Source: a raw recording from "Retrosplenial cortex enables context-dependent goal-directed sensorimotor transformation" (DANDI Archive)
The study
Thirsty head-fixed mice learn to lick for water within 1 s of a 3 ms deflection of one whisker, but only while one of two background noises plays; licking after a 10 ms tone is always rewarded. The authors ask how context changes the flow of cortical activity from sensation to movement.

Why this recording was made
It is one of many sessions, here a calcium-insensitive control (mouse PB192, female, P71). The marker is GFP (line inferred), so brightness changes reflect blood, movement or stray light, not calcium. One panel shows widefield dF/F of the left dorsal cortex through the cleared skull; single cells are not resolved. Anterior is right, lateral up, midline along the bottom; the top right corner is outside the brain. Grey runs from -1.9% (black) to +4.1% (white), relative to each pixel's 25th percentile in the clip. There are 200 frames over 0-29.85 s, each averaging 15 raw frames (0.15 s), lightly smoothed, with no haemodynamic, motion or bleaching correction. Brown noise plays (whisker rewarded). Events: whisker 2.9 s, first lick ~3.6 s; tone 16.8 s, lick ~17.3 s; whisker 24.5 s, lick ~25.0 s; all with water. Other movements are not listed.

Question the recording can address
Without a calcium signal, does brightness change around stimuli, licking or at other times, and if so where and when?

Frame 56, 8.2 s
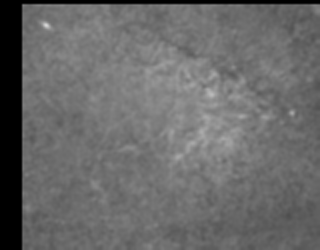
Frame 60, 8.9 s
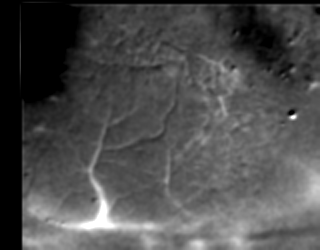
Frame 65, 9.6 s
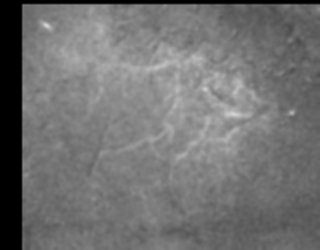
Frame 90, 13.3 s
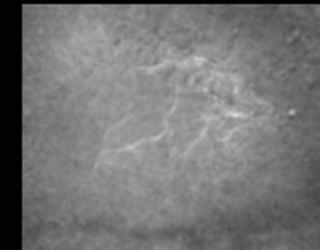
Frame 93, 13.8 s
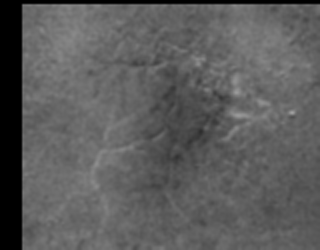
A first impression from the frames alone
Arterial filling does not scale with the movement signature, and may depend on time since the last filling. Seen: the 8.6-8.9 s movement saturates the vein-sinus junction and shadows both margins, yet the central arteries do not clearly darken and the weak change near 10.2 s is small. The movement at about 12.8 s gives a weaker venous signal and no posterolateral shadow, but is followed by clear central dimming at 13.8 s. The third rewarded bout has a strong, long venous signal but weaker filling. Inference: response strength may follow the interval since the previous large filling. It was nearly absent about 5 s after the first lick, weak about 8 s after the second bout's first lick, and strong about 14 s after the first bout. The arteries looked narrow again by 24.6 s, so starting calibre alone does not readily explain the weak third response. Differences in type of movement, arousal or reward could produce the same ordering, and there are very few events.

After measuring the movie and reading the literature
Artery filling roughly follows movement length, cause unclear
In one mouse with no calcium indicator, cortical surface arteries filled with blood a second or two after most movements, more after longer ones (9 events), but one of the key events does not fit and the data cannot show whether the time since the last filling also matters.

The test that would settle this could not be run: there is no scored movement, the images are clipped, and interval is almost the same variable as how constricted the arteries were beforehand.

What is seen. The mouse carries GFP, so darker arteries mean more blood and brighter veins less. Relative to neighbouring tissue, two independent artery masks give nearly the same trace (r=0.98). The first reader's events are there. The 8.7 s movement brightens the vein strongly but lowers the artery signal only 0.34, against about 1.7 for the first two licking bouts. The 12.3-12.8 s movement has a weaker vein signal and a larger drop, 0.84. Bout 3 drops 1.23 and is centred more anterolaterally. The dips look like arteries and tissue, not motion relief.

What fits. Over nine events in two clips of this one mouse, the drop follows how long the vein stays bright (r=0.89). A kernel fitted on the other session predicts this clip with r=0.93 and 5 of 6 event drops within 0.3, including the weak 8.7 s and third-bout responses, without using the interval.

What does not. The 12.8 s event is missed. Raw venous peak also correlates (r=0.76), not reliably worse than duration, and up to 72% of vein pixels are clipped in these peaks. Starting level and motion-texture duration predict equally well. In the six long bouts duration gives only r=0.69. In PB191 two venous events over 1 s, about 4 s after a filling, produce none. The claim is therefore limited to this mouse, and cause is untested.

The interval idea remains open. The drop rises with interval (r=0.84, n=7), and residuals lean that way in 10 of 10 model variants (r=0.42-0.74); PB191's two misses agree. Yet interval and starting level correlate at 0.85-0.87, rewarded bouts tend to have the longer intervals, a movement 7 s after a full filling still drops 1.2, and PB193 has a drop of 0.8 about 4 s after another event.

Processing. Averaging 15 frames and 0.8 px smoothing cannot create one-to-two-second artery dips. The per-clip baseline prevents exact comparison of levels between clips, clipping compresses large events, and a 30 s excerpt hides what preceded the first bout.

Known work. The source paper gives only trial averages for GFP mice in the captions and passages read. PMC11931294 already reports early venous loss independent of locomotion size with arterial gain that scales. What is left as new is the licking-task setting and an untested interval hypothesis. Whole sessions with movement video would test it.

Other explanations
1) Time since last filling. For: drop versus interval r=0.84, n=7 (0.73, n=6, without 28.4 s); residuals after the duration model lean positive in 10 of 10 variants, r=0.42-0.74; PB191's two events about 4 s after a filling show none. Against: interval and starting level are collinear (r=0.85-0.87); model residuals at 8.7 s and bout 3 are near zero in the held-out test; 7 s after a filling the same mouse drops 1.2; PB193's 4 s case drops 0.8. Independent effect about 0.18.
2) Starting calibre: constricted arteries have more room to dilate. For: r=0.85 over 9 events, 0.79 in the 6 long bouts. Against: partly arithmetic (a drop measured from a higher start is larger); 0.65 without 28.4 s; in PB191 a bout starting at -0.16 drops 0.91, though it was already falling. Contributor about 0.35.
3) Different behaviour, reward or arousal. For: the longest intervals are mostly rewarded bouts; bout 3 darkens a more anterolateral territory; the 12.8 s event lacks the shadow. Contributor about 0.5.
4) Motion, focus or display artefact. Against: vessel-shaped darkening, same arteries in two sessions, trough 1-2 s after movement. About 0.03 for the artery signal; margin shadows and relief edges are movement artefacts. Floor clipping shrinks bouts 1 and 2, the wrong direction to create bout 3's deficit; ceiling clipping does affect the peak comparison.

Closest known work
Nearest, PMC11931294 (opened, passages): 2343 locomotion events in awake mice. Large draining veins lose blood early, by an amount unrelated to locomotion size (p=0.98), while the arterial rise scales with locomotion. Same: early vein loss, then arterial gain that does not follow the vein's amplitude. Different: treadmill locomotion, haemoglobin spectroscopy. Left as new: only that a like dissociation is suggested around licking-task movements in GFP widefield; the interval idea is untested there in the passages read.
PMC7713412 (opened, passages): cortical vascular responses fall across repeated runs in rats with running constant. Same: history dependence at matched behaviour. Different: over 10-20 runs or minutes, not seconds.
PMC9010417 (opened, passages): locomotion amount and timing change sensory-evoked haemodynamics. No interval between fillings.
PMC8802326 (abstract only): fidgets drive haemodynamic signals in awake rodents. PMC7556878 (abstract only): locomotion drives arterial dilation.

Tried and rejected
My first report said that duration, not venous brightness, predicts filling and that the vein is an all-or-none marker. Withdrawn: raw peak also correlates (r=0.76), is graded from 1.6 to 4.6, and is clipped. An early convolution fit reused the wrong kernel and its rerun crashed; redone in a check. Posterolateral shadow and edge texture transfer less well to this clip (R2 0.39 and 0.65 versus 0.86). Partial correlation of interval given venous duration (0.83, n=7) favours the interval idea but is not relied on: n is tiny and interval is collinear with start. PB191 and PB193 masks each come from one bout of the same clip, so that bout is favoured. Four searches found no paper on seconds-scale interval dependence; title and abstract search only.

